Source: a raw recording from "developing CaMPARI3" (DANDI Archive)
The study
CaMPARI is a fluorescent calcium sensor that violet light converts permanently from green to red while calcium is high. Its fluorescence also dims reversibly on binding calcium, the opposite sign to GCaMP. CaMPARI1 and candidate variants were expressed in mice with viral vectors and compared by two-photon imaging of visual cortex.

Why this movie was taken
To test CaMPARI1 variant 17 in a living mouse (phpV17-1, P60) during visual stimulation; stimulus type and timing are not stored. A PHP.N-capsid virus was injected retro-orbitally. Imaging was at 950 nm, 140 µm deep by the recording's name. Left: fluorescence, fixed contrast. Right: same area, fall below each pixel's 85th percentile in this clip, in noise units, 1 (black) to 10 (white), so dimming appears bright. The clip covers 0 to 59.6 s in 150 frames, each averaging 12 raw frames (about 0.4 s), smoothed in time and space. It is a 172x172 px crop of a 512x512 field, enlarged 2-fold; scale not recorded. Crop and excerpt were placed using the authors' traces, so not a random sample. Motion and bleaching were not corrected; noise mottle, tissue movement, bleaching, stray light or vessel shadows can also show on the right.

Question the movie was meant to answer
Does the fluorescence of this variant change during the recording, and if so where, when and for how long?

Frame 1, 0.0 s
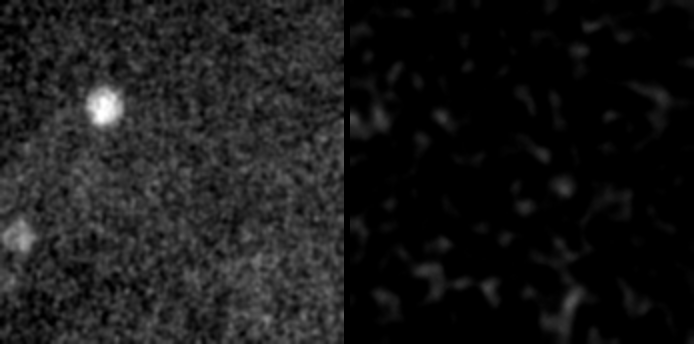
The system is a patch of visual cortex in a living mouse, probably upper layer 2/3 at this depth, where neurons carry CaMPARI1 variant 17 delivered through the blood by a PHP.N virus. When a neuron fires, voltage-gated channels admit calcium. In CaMPARI, calcium-loaded calmodulin grips its partner peptide and distorts the attached fluorescent protein, so the unconverted sensor dims, then recovers as pumps and exchangers clear calcium. Violet light would make the green-to-red change permanent, but this recording asks only about the reversible dimming: whether visually driven activity lowers fluorescence, in which cells and for how long.

One compact, strongly fluorescent cell body stands out, with a fainter one at the tissue crop's edge, against a weak, grainy background that is probably neuropil plus out-of-focus cells. Sparse or uneven expression, or a focal plane missing most somata, could explain why so few are visible. Their round shape suggests somata, but cell type cannot be told from this frame.

Both cells seem near their bright, presumably low-calcium state: the dimming map shows only faint scattered mottle, with no cell-shaped drop at either soma. Brightness alone does not measure calcium, since it also reflects how much sensor each cell contains.

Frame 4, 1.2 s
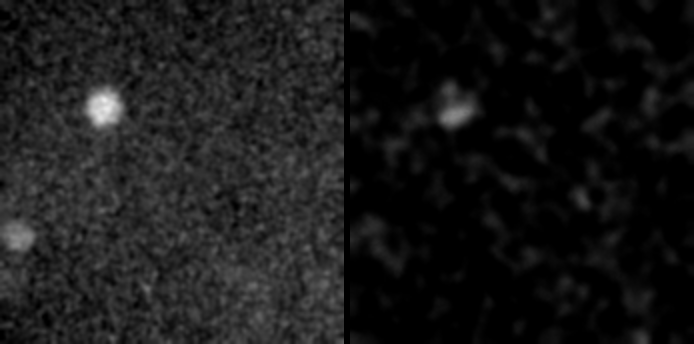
The brightly labelled neuron is beginning to lose fluorescence, the change expected if calcium is rising in its soma and loading the sensor. At 0.4 s its drop is still close to the surrounding mottle. By 0.8 s dimming covers part of the cell body, and by 1.2 s the soma as a whole is about 13% below its starting level. A short run of spikes opening voltage-gated calcium channels would probably produce such a build-up, but smoothing over time blurs the onset, so the rise cannot be used to measure calcium entry or sensor binding speed.

The dimming is stronger in one half of the soma, which could reflect noise or uneven sensor distribution. A sideways shift would only move light from one edge to another, and here the whole cell loses light while barely changing position, so a change in depth is the more serious rival. The fainter neuron at the crop's edge dims at the same time by a similar fraction, near its noise limit, and the background falls by about 1%. Shared network drive, a depth shift or a dip in light could each link them. Whether a visual stimulus drove this is unknown.

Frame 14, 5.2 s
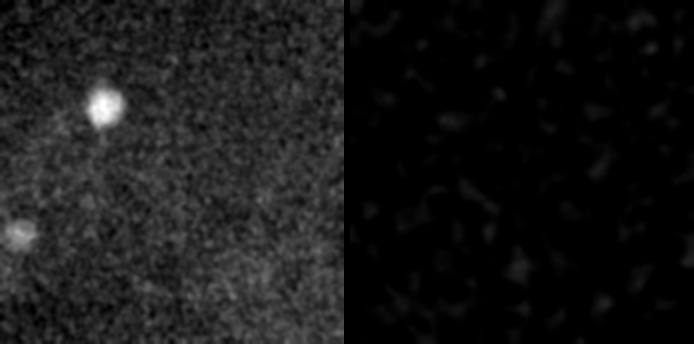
The brightly labelled neuron recovers its fluorescence, as expected if calcium is being pumped and exchanged out of the soma and calmodulin is letting go of its partner peptide. The drop is deepest near 1.6 s, when the soma is about 16% below its level at 5.2 s. About half of it remains at 4.0-4.4 s, and it is almost lost in the mottle by 5.2 s. The episode lasts between 4 and 5 s. That is long for the calcium transient of one brief spike, but parent CaMPARI1 releases calcium at only about 0.29 per second, a half-time near 2.4 s [PMC6202339]. If this variant is similar, slow unbinding could account for most of the tail, without repeated firing.

Sideways movement is a poor explanation, because light from the whole soma falls and returns while the cell hardly moves; a depth shift is still possible. The fainter neuron dips with the bright one, by roughly the same fraction at 1.2-1.6 s, but has mostly recovered by 2.8 s, while the bright soma is still clearly dim. The start may therefore be shared, but the long tail belongs to the bright neuron.

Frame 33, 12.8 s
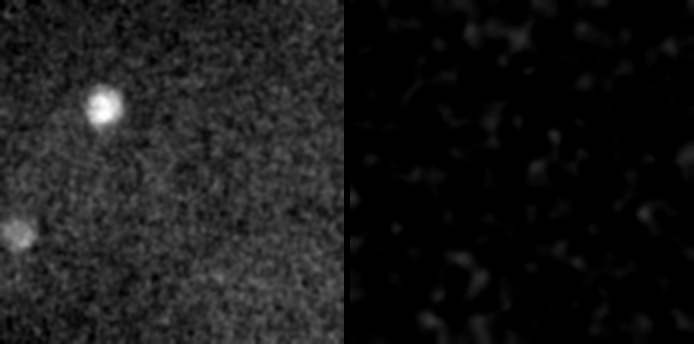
The brightly labelled neuron stays near its bright, presumably low-calcium state for more than 7 s after recovering, so its calcium is probably held low by pumps and exchangers, with too little firing to load much sensor. Its soma remains bright from 5.2 to 12.8 s, apart from a brief fall of a few per cent around 10 s, where the faint spot on it is no stronger than the surrounding mottle. Single spikes could still go undetected.

This steady level shows that the earlier dimming was reversible, which simple bleaching would not produce. It also weakens sideways movement as the cause: the cell's position varies at least as much now as it did during the drop, without bringing the drop back. A temporary change in depth is harder to exclude.

The fainter neuron also shows no clear drop. A weak round patch at the opposite crop edge, at 8.8 s and fainter at 12.8 s, has no distinct cell beneath it, so it cannot be assigned to a neuron.

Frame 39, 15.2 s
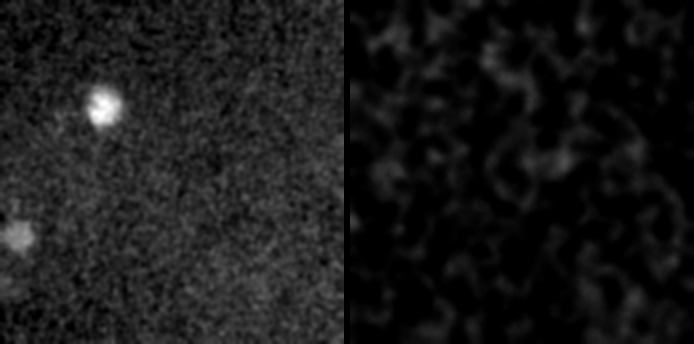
The brightly labelled neuron still shows no sign of a renewed calcium rise: its soma stays bright through 15.2 s with no cell-shaped drop, so it is probably still firing little. The fainter neuron also stays near its earlier level. What changes is the tissue around them. From about 14.4 s, dimming spreads through the background, and by 15.2 s it is widespread.

Each patch is irregular and near noise level, but the fall is real when averaged: the background loses about 1.4% of its recorded level, with every part of the crop lower than at 13 s. This could be calcium rising in many fine dendrites and axons of the neuropil as the local network becomes active, since their summed signal is diffuse. Its even spread is equally compatible with less non-specific light. A proportional loss of excitation light should dim the bright soma too, and the soma's light above its surroundings hardly changes, so that seems less likely. A drop in stray light, a shift in depth or a change in blood volume is also possible. A faint patch beside the bright neuron fades after 14.4 s and has no visible cell beneath it.

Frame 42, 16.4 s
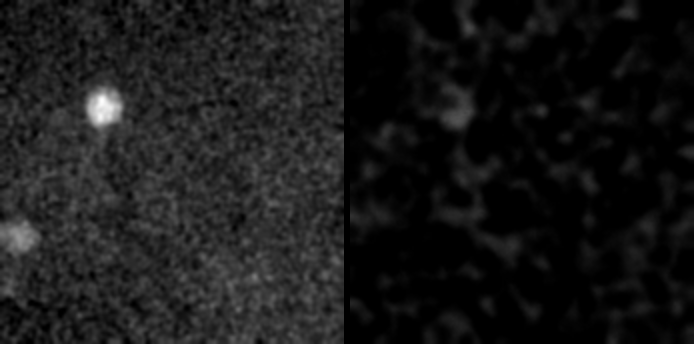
The brightly labelled neuron probably begins a second calcium rise, since fluorescence starts to fall at its soma while the diffuse dimming around it eases. No drop has the shape of the cell at 15.2-15.6 s. A crescent appears over the soma at 16.0 s and is slightly stronger and more compact by 16.4 s, when the soma as a whole has lost about 9% of its light since 15.2 s. Renewed firing that opens voltage-gated calcium channels could load the sensor this way, but the drop is still small and the soma remains bright.

The crescent partly surrounds a weaker centre. Sensor held in cytoplasm around a nucleus could give this pattern, and noise could too. A sideways shift alone would not, because it would not lower the light of the whole cell; a depth shift could. The fainter neuron shows no clear drop. A faint trail beyond the soma could be a dendrite, but is no stronger than mottle.

The background is only partly recovered, so its fall lasts longer than a second and overlaps the soma's drop. Shared network activity could link them, but nothing here identifies the background change as neuropil calcium.

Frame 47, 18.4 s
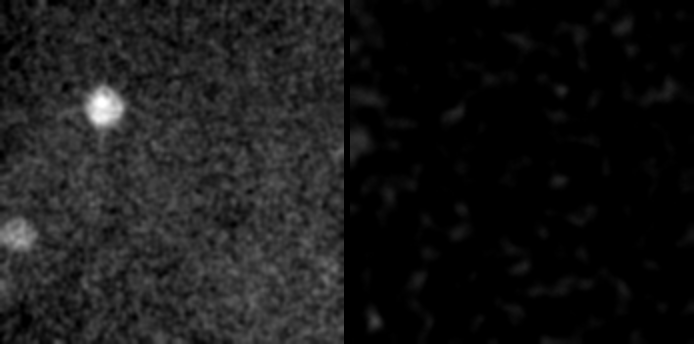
The brightly labelled neuron recovers from a second, weaker fluorescence drop, as it would if a small calcium load were cleared and the sensor released it. The dimming spreads from a crescent to most of the soma by 16.8-17.2 s without deepening, narrows to a strip at 17.6 s, and is down to mottle level by 18.4 s. The drop lasts about 2 s and is about two-thirds as deep as the first, so fewer spikes probably drove it, if spikes did.

The speed of recovery raises a doubt. About three-quarters of the drop disappears between 17.2 and 18.4 s, whereas parent CaMPARI1, releasing calcium at about 0.29 per second [PMC6202339], would lose only about 30% in that time. Either this variant unbinds faster than its parent, which its slow first recovery does not suggest, or part of the change was not calcium. A small change in depth is the main rival: the soma looks slightly larger and brighter at the end, and the background mottle fades alongside its recovery. The whole soma lost light, so a sideways shift is not enough. The fainter neuron again shows no clear drop. The trail beyond the soma does not persist, so it gives no evidence of dendritic calcium.

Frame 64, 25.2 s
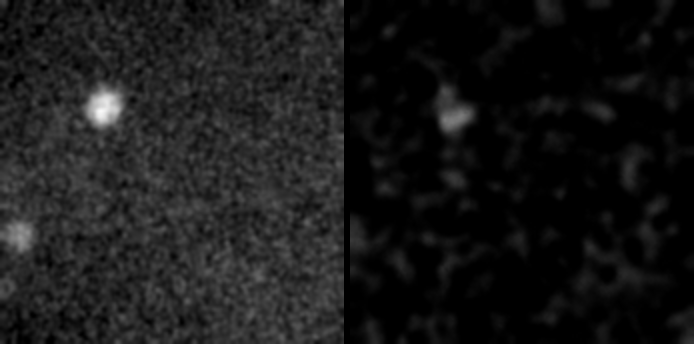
The brightly labelled neuron probably starts a third calcium rise, after about 6 s near its bright, low-calcium state. Its soma shows no cell-shaped drop through 24.0 s, then starts to fade, and by 25.2 s the whole cell has lost about 15% of its light, with the clearest dimming over one half and a weaker extension along one side. Renewed spiking that opens voltage-gated channels could load the sensor within this roughly 1 s window.

Some of the fall may be shared. The fainter neuron is also duller, with a patch at its edge just above mottle, and the background falls by about 1%. A simple light dip is a poor explanation, because an equally large background fall near 15.2 s left the bright soma almost unchanged. A depth shift could affect both cells, and so could shared network drive; the frames do not separate them. Sideways movement would not remove light from the whole soma, although the drop is lopsided.

A faint process seems to leave the bright soma at 18.4-20.8 s, possibly a dendrite. Weak dimming spots lie roughly along its line at 25.2 s, but are no stronger than mottle, so dendritic calcium remains unproven.

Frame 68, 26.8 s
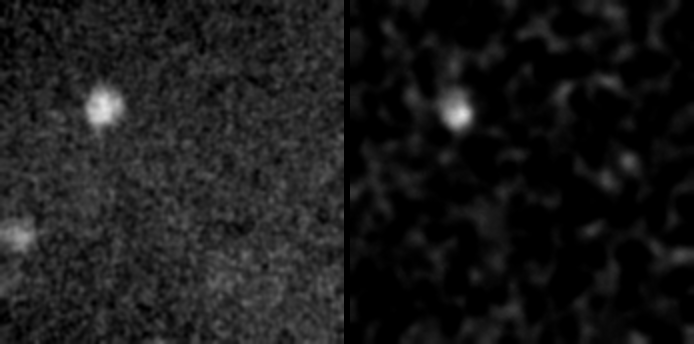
The brightly labelled neuron's third calcium rise has probably reached a plateau. The soma's fluorescence falls to about 21% below its bright level by 25.6 s and then holds almost steady to 26.8 s, while the mapped drop fills in from a lopsided patch to a rounded area over most of the cell body. In other neurons, somatic calcium rises within milliseconds of a spike. A fall spread over about 1 s and then held suggests that continued firing adds calcium about as fast as pumps remove it. Slow unbinding of the kind known for parent CaMPARI1 [PMC6202339] would also hold the signal down, and smoothing over time stretches the fall.

The fainter neuron dims with the bright one, by a similar fraction at 25.6 s, but has regained about half of that loss by 26.8 s while the bright soma stays down. The onset may therefore reflect shared drive or a shared depth change, but the maintained drop is the bright neuron's own. Movement is not excluded: the drop is still deepest toward one side, and background mottle increases. The spots along the possible dendrite fade rather than strengthen, so they give no support for dendritic calcium.

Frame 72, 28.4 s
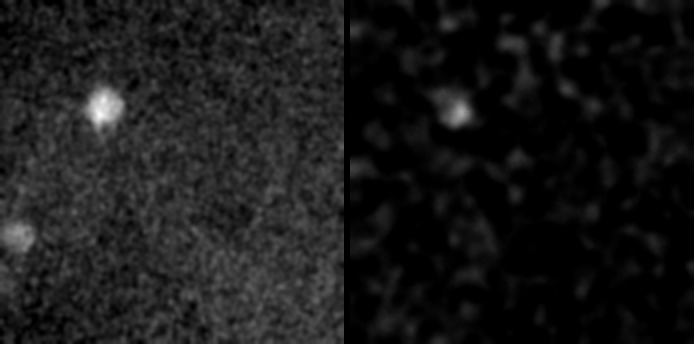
The brightly labelled neuron's third calcium rise probably peaks and begins to reverse. The drop covers almost the whole soma at 27.2-27.6 s, when fluorescence is about 24% below its bright level, weakens slightly at 28.0 s, and is clearly smaller by 28.4 s. Firing has probably slowed enough for pumps and exchangers to remove calcium faster than it enters, letting calmodulin release its peptide.

Only about 30% of the drop is lost in these last 0.8 s, not far from the roughly 20% expected from the unbinding rate of parent CaMPARI1 [PMC6202339]. So the sensor itself may set the pace of recovery, and the frames cannot say how abruptly firing ended. A drop held near its maximum for about 2 s still fits a sustained burst better than one spike.

The broad cover at the peak argues against sideways movement, but the remaining drop is lopsided again, so a shift in depth is still possible. The fainter neuron dims again at 27.6-28.0 s, by about a fifth, and begins to recover with the bright one. The peak is therefore not private to one cell: shared drive, or a shared change in depth, may add to it.

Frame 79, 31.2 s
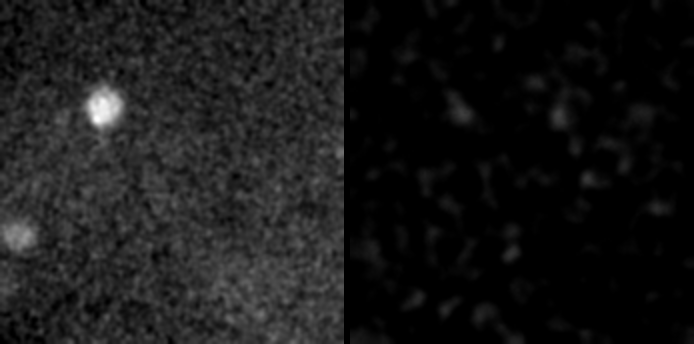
The brightly labelled neuron is still returning toward its low-calcium state as pumps and exchangers clear the remaining load and calmodulin lets go of its peptide. The drop at its soma shrinks from a strong patch at 28.4 s to a weak one by 29.6 s and lingers. By 31.2 s it is little stronger than a spot elsewhere with no cell beneath it, yet the soma as a whole is still about 9% below its bright level. The third episode has thus lasted more than 6 s and is not finished.

The tail has the pace expected of the sensor. Parent CaMPARI1 releases calcium at about 0.29 per second [PMC6202339], which would leave about 35% of the peak drop after 3.6 s, close to what remains. Slow unbinding alone could therefore explain the tail, so it gives no evidence that firing continued, although a few late spikes could also prolong it.

The last remnant lies toward one edge of the soma, where a slight shift could contribute. A patch near a short process below the soma appears around 29.2 s but soon fades, too weak to show dendritic calcium. The fainter neuron also stays somewhat dim, close to its noise limit.

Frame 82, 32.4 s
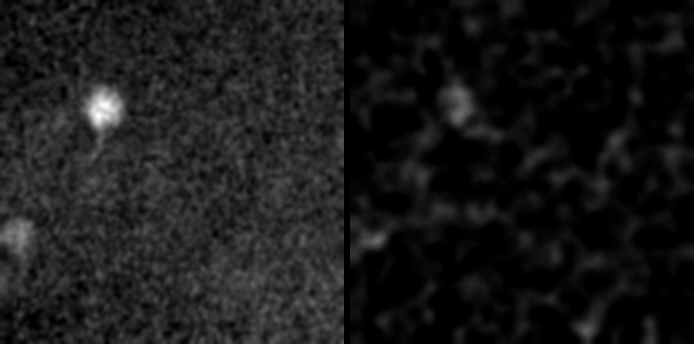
The tissue has probably shifted slightly in depth, so the bright neuron's new fluorescence drop is not good evidence of a fourth calcium rise. A thin process, probably a dendrite or axon, comes into view below its soma, faint at 31.2-31.6 s and distinct by 32.0-32.4 s. Calcium entering this process should dim the sensor there, so its brightening fits a change of optical plane better, though recovery from an earlier calcium load could also contribute.

Over the same second, the weak remnant at the soma spreads and strengthens to cover much of the cell body, yet the soma stays bright. The fainter neuron changes outline and gains a patch of dimming, and mottle rises across the tissue. Renewed firing could add to the soma's drop, but this shared timing favours movement. It also makes the similarly weak second episode less secure as a calcium rise; the deeper third is less affected.

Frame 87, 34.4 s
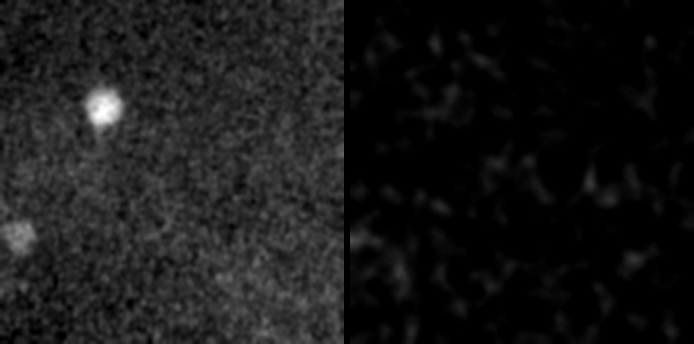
The tissue probably settles back toward its earlier depth, and both neurons regain fluorescence as it does. The thin process below the bright soma, distinct at 32.4 s, fades by 33.2 s and does not return. A calcium rise could dim the process too, but no drop with its shape appears, so its leaving the optical plane is more likely. The bright soma is lowest at 32.8 s, about 15% below its bright level, then recovers steadily; by 34.4 s its drop is near mottle level, while the surrounding mottle also declines.

The fainter neuron now shows its deepest drop, about a third of its light. It spreads over much of the visible soma at 32.8-33.6 s and is weaker but not gone by 34.4 s. The two cells reach their lowest points together, within the time resolution, and recover together. That fits a shared cause, such as the depth shift, better than two separate calcium rises. Shared network drive could also synchronise them, but it would not bring a process into view. The fainter cell loses a larger share, as it might if it lies nearer the edge of the optical plane. Neither drop is secure evidence of firing.

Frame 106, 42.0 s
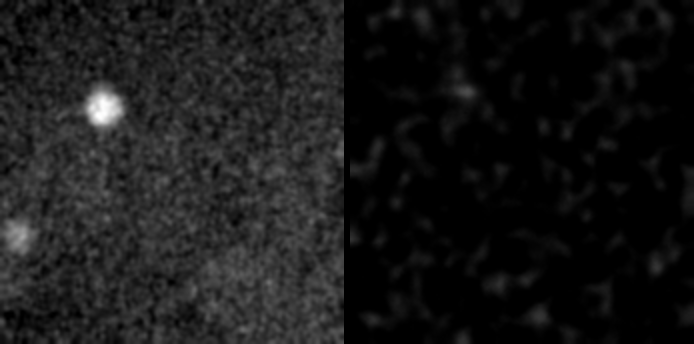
The brightly labelled neuron stays near its bright, presumably low-calcium state for most of these 7.6 s, so calcium extrusion probably keeps pace with whatever little firing occurs. Its soma shows no cell-shaped drop from 35.6 to 40.8 s. At 38.4-39.2 s it is the brightest it has been, so bleaching has cost it little sensor signal. The fainter neuron brightens in the same second. Calcium falling below its usual level in both cells could do this, but a small change in depth that centres both in the optical plane is at least as likely.

The bright soma then fades, and at 42.0 s it is about 12% below that maximum, with a small dimming spot on one upper edge. This could be the start of another calcium rise, but the spot is only a little above mottle, and part of the fall is simply the end of the brightening. The fainter neuron shows no clear drop below its usual level.

Background dimming spreads widely at 40.8 s, about 1% below its level near 38 s, and eases by 42.0 s, as it did before the second episode. Shared network activity could link the two, but movement or a change in stray light is at least as likely.

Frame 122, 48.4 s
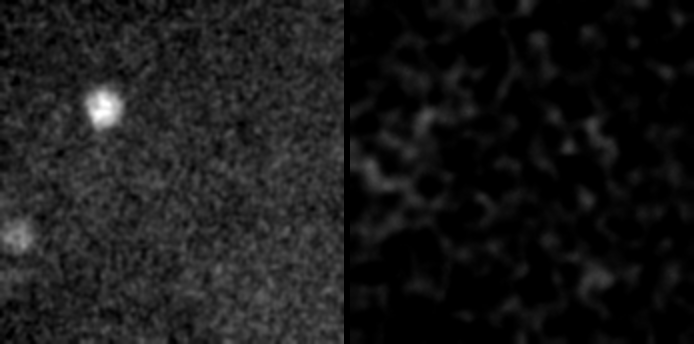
The brightly labelled neuron has a small, brief drop, returns to its bright state, and then starts to fade again. The spot on its upper edge is joined by a second spot lower on the soma, and at 42.8 s the cell as a whole is about 9% below its usual bright level, only just above noise. It is back to normal by 44.0 s. Most of this recovery takes about 0.8 s, much faster than parent CaMPARI1 releases calcium [PMC6202339], so movement or noise explains it at least as well as a few spikes. At 46.8-47.6 s the soma is as bright as it has ever been, so extrusion probably keeps calcium low and bleaching has cost little signal. The fainter neuron shows no clear drop in this time.

By 48.4 s the bright soma is about 12% below its level at 47.2 s, although its drop is still broken and faint on the map, and the fainter neuron is also dimmer. Patchy dimming appears in the tissue between the two cells, with no visible cell beneath it. Calcium rising in fine dendrites and axons is possible, but the patches are irregular. A change in stray light, blood volume or depth would look similar, and would affect both cells together.

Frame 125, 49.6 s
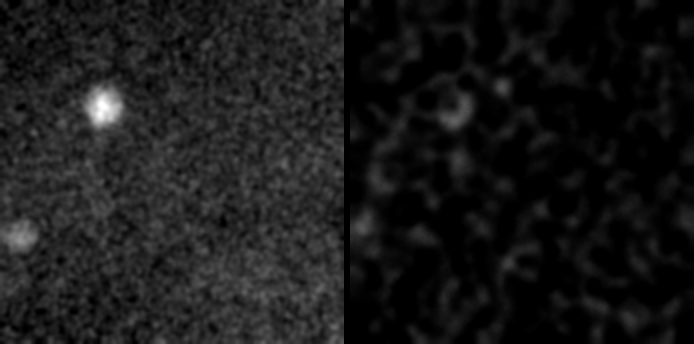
The bright neuron may be starting another small calcium rise, but tissue movement in depth explains the change at least as well. At 48.8 s its soma carries faint, broken dimming. By 49.2 s this becomes a crescent, and by 49.6 s the crescent is slightly stronger along the lower and right sides. The cell as a whole is about 12% below its bright level, while its centre hardly dims. A few spikes could load sensor in the cytoplasm around a weaker nuclear centre, as suggested for the second episode; a slightly different optical slice through the cell could do the same.

The fainter neuron dims clearly at the same time, losing about a quarter of its light by 49.2 s, as it appears to move slightly inward from the crop edge. The two drops lie on different sides of their cells, so one uniform sideways shift does not explain both; tissue distortion or a change in depth could, and so could activity shared by both cells. A faint streak below the bright soma may be the earlier process returning, which would favour depth.

The patches between the cells weaken and change shape, giving little support for neuropil activity.

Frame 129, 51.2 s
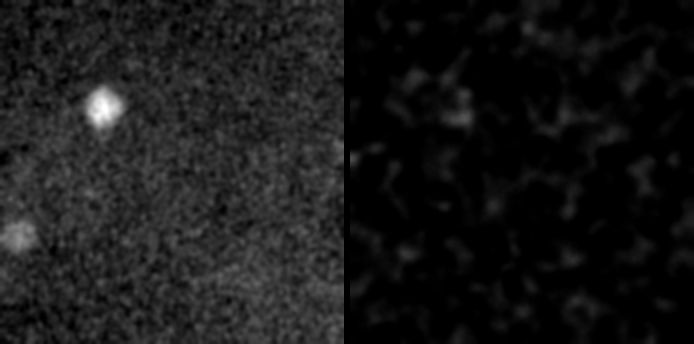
The bright neuron's small fluorescence drop persists and only begins to reverse, as it might if a modest calcium load were slowly being released by the sensor. The crescent fills in slightly at 50.0 s, covering more of the lower soma, then weakens and contracts from 50.4 s. At 51.2 s a U-shaped remnant still lies along the lower and right sides, above mottle, and the soma as a whole is still about 10% below its bright level, against 12% at the peak. The drop never covers the upper left of the cell, which keeps it weaker evidence for firing than the third episode.

The fainter neuron recovers sooner: it regains more than half of its lost light by 51.2 s, as that cell settles slightly outward again. If movement caused both drops, they might be expected to reverse together, so the bright soma's slower recovery leaves some room for slow unbinding of calcium. Two cells at different depths need not follow movement equally, however.

Weak dimming below the bright soma is streak-like at 50.0 s, roughly where the thin process appeared earlier. It broadens into a block by 50.8 s and then fades, so noise or background change fits better than dendritic calcium. The process itself does not become distinct, which weakens the earlier suggestion that it was returning.

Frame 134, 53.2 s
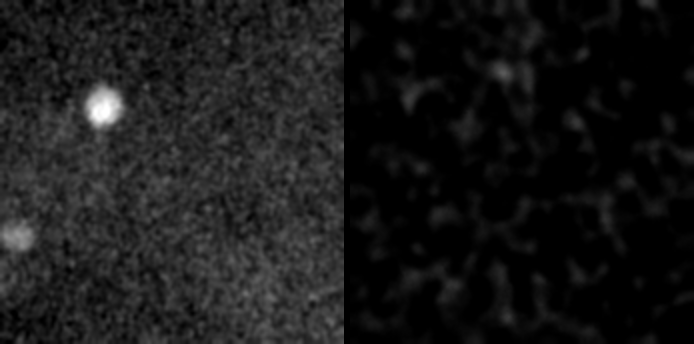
The brightly labelled neuron completes its recovery and returns toward its bright, presumably low-calcium state, where extrusion probably keeps pace with little firing. The remnant on its soma is fainter but more spread out at 51.6 s and merges with the mottle by 52.4 s. By 53.2 s no cell-shaped drop is left, and the cell body is bright and round, within about 3% of its usual bright level. Counted from the first fading at 48.4 s, this episode lasts between 4 and 5 s, about as long as the first. Recovery over these seconds is roughly at the pace of parent CaMPARI1, whose unbinding half-time is near 2.4 s [PMC6202339], so slow release by the sensor could produce it. Tissue settling could too, since the soma's outline becomes rounder as the drop disappears.

The fainter neuron shows no clear drop. A small patch of dimming strengthens at 52.8-53.2 s in the tissue beyond the bright soma, but it has no visible cell beneath it and is barely above mottle, so it is no evidence of neuropil calcium.

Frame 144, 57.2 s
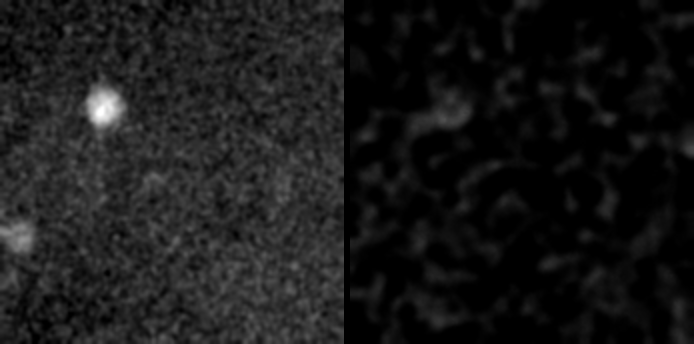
The brightly labelled neuron stays near its bright, presumably low-calcium state for about 3 s, then probably begins another calcium rise. Its soma is bright, with no cell-shaped drop, from 54.0 to 56.4 s, so the previous episode's tail has fully cleared and bleaching has still cost little sensor signal. It then fades quickly, and at 57.2 s the cell as a whole is about 13% below that level, with a ring of dimming strongest along its lower side and clearly above mottle. Renewed spiking could load cytoplasmic sensor around a weaker nuclear centre this way.

Tissue movement is less convincing than before. The fainter neuron changes outline at the same moment, but its light hardly falls with the bright cell's, and the background falls by less than 1%. A change in depth that affects only one cell is still possible, and mottle rises across the tissue. Dimming also trails sideways from the soma, where no process is visible, so it cannot be called dendritic calcium. The patch beyond the soma at 53.2 s is gone by 54.0 s, which fits noise.

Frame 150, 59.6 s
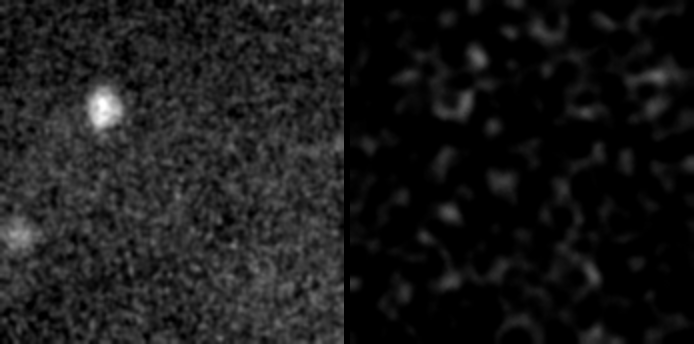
The brightly labelled neuron's last calcium rise, if it is one, peaks and is only partly cleared when the recording ends. The drop fills in from a ring at 57.2 s to cover most of the soma by 58.0-58.4 s, when fluorescence is about 18% below its bright level, nearly as deep as in the first episode. Continued firing loading the sensor could produce this. It then weakens from 58.8 s and retreats to a U along the lower and right sides, leaving the soma about 10% down at 59.6 s, consistent with calcium extrusion and release by the sensor.

This is among the better evidence for calcium, because the drop is deep, covers the cell, and is not matched by a new fall in the fainter neuron or the background. The final rim could still come from movement: the soma looks narrower and the fainter neuron rounder. A small spot at the fainter neuron's lower edge at 58.0-58.8 s also fits a shift. Background patches at 59.6 s match no cells.

Overall, this neuron dims reversibly several times, mostly for about 2-7 s. The drop from about 24.4 s is the deepest, but it is partly shared with the fainter neuron. Without stimulus timing, none can be called a visual response.

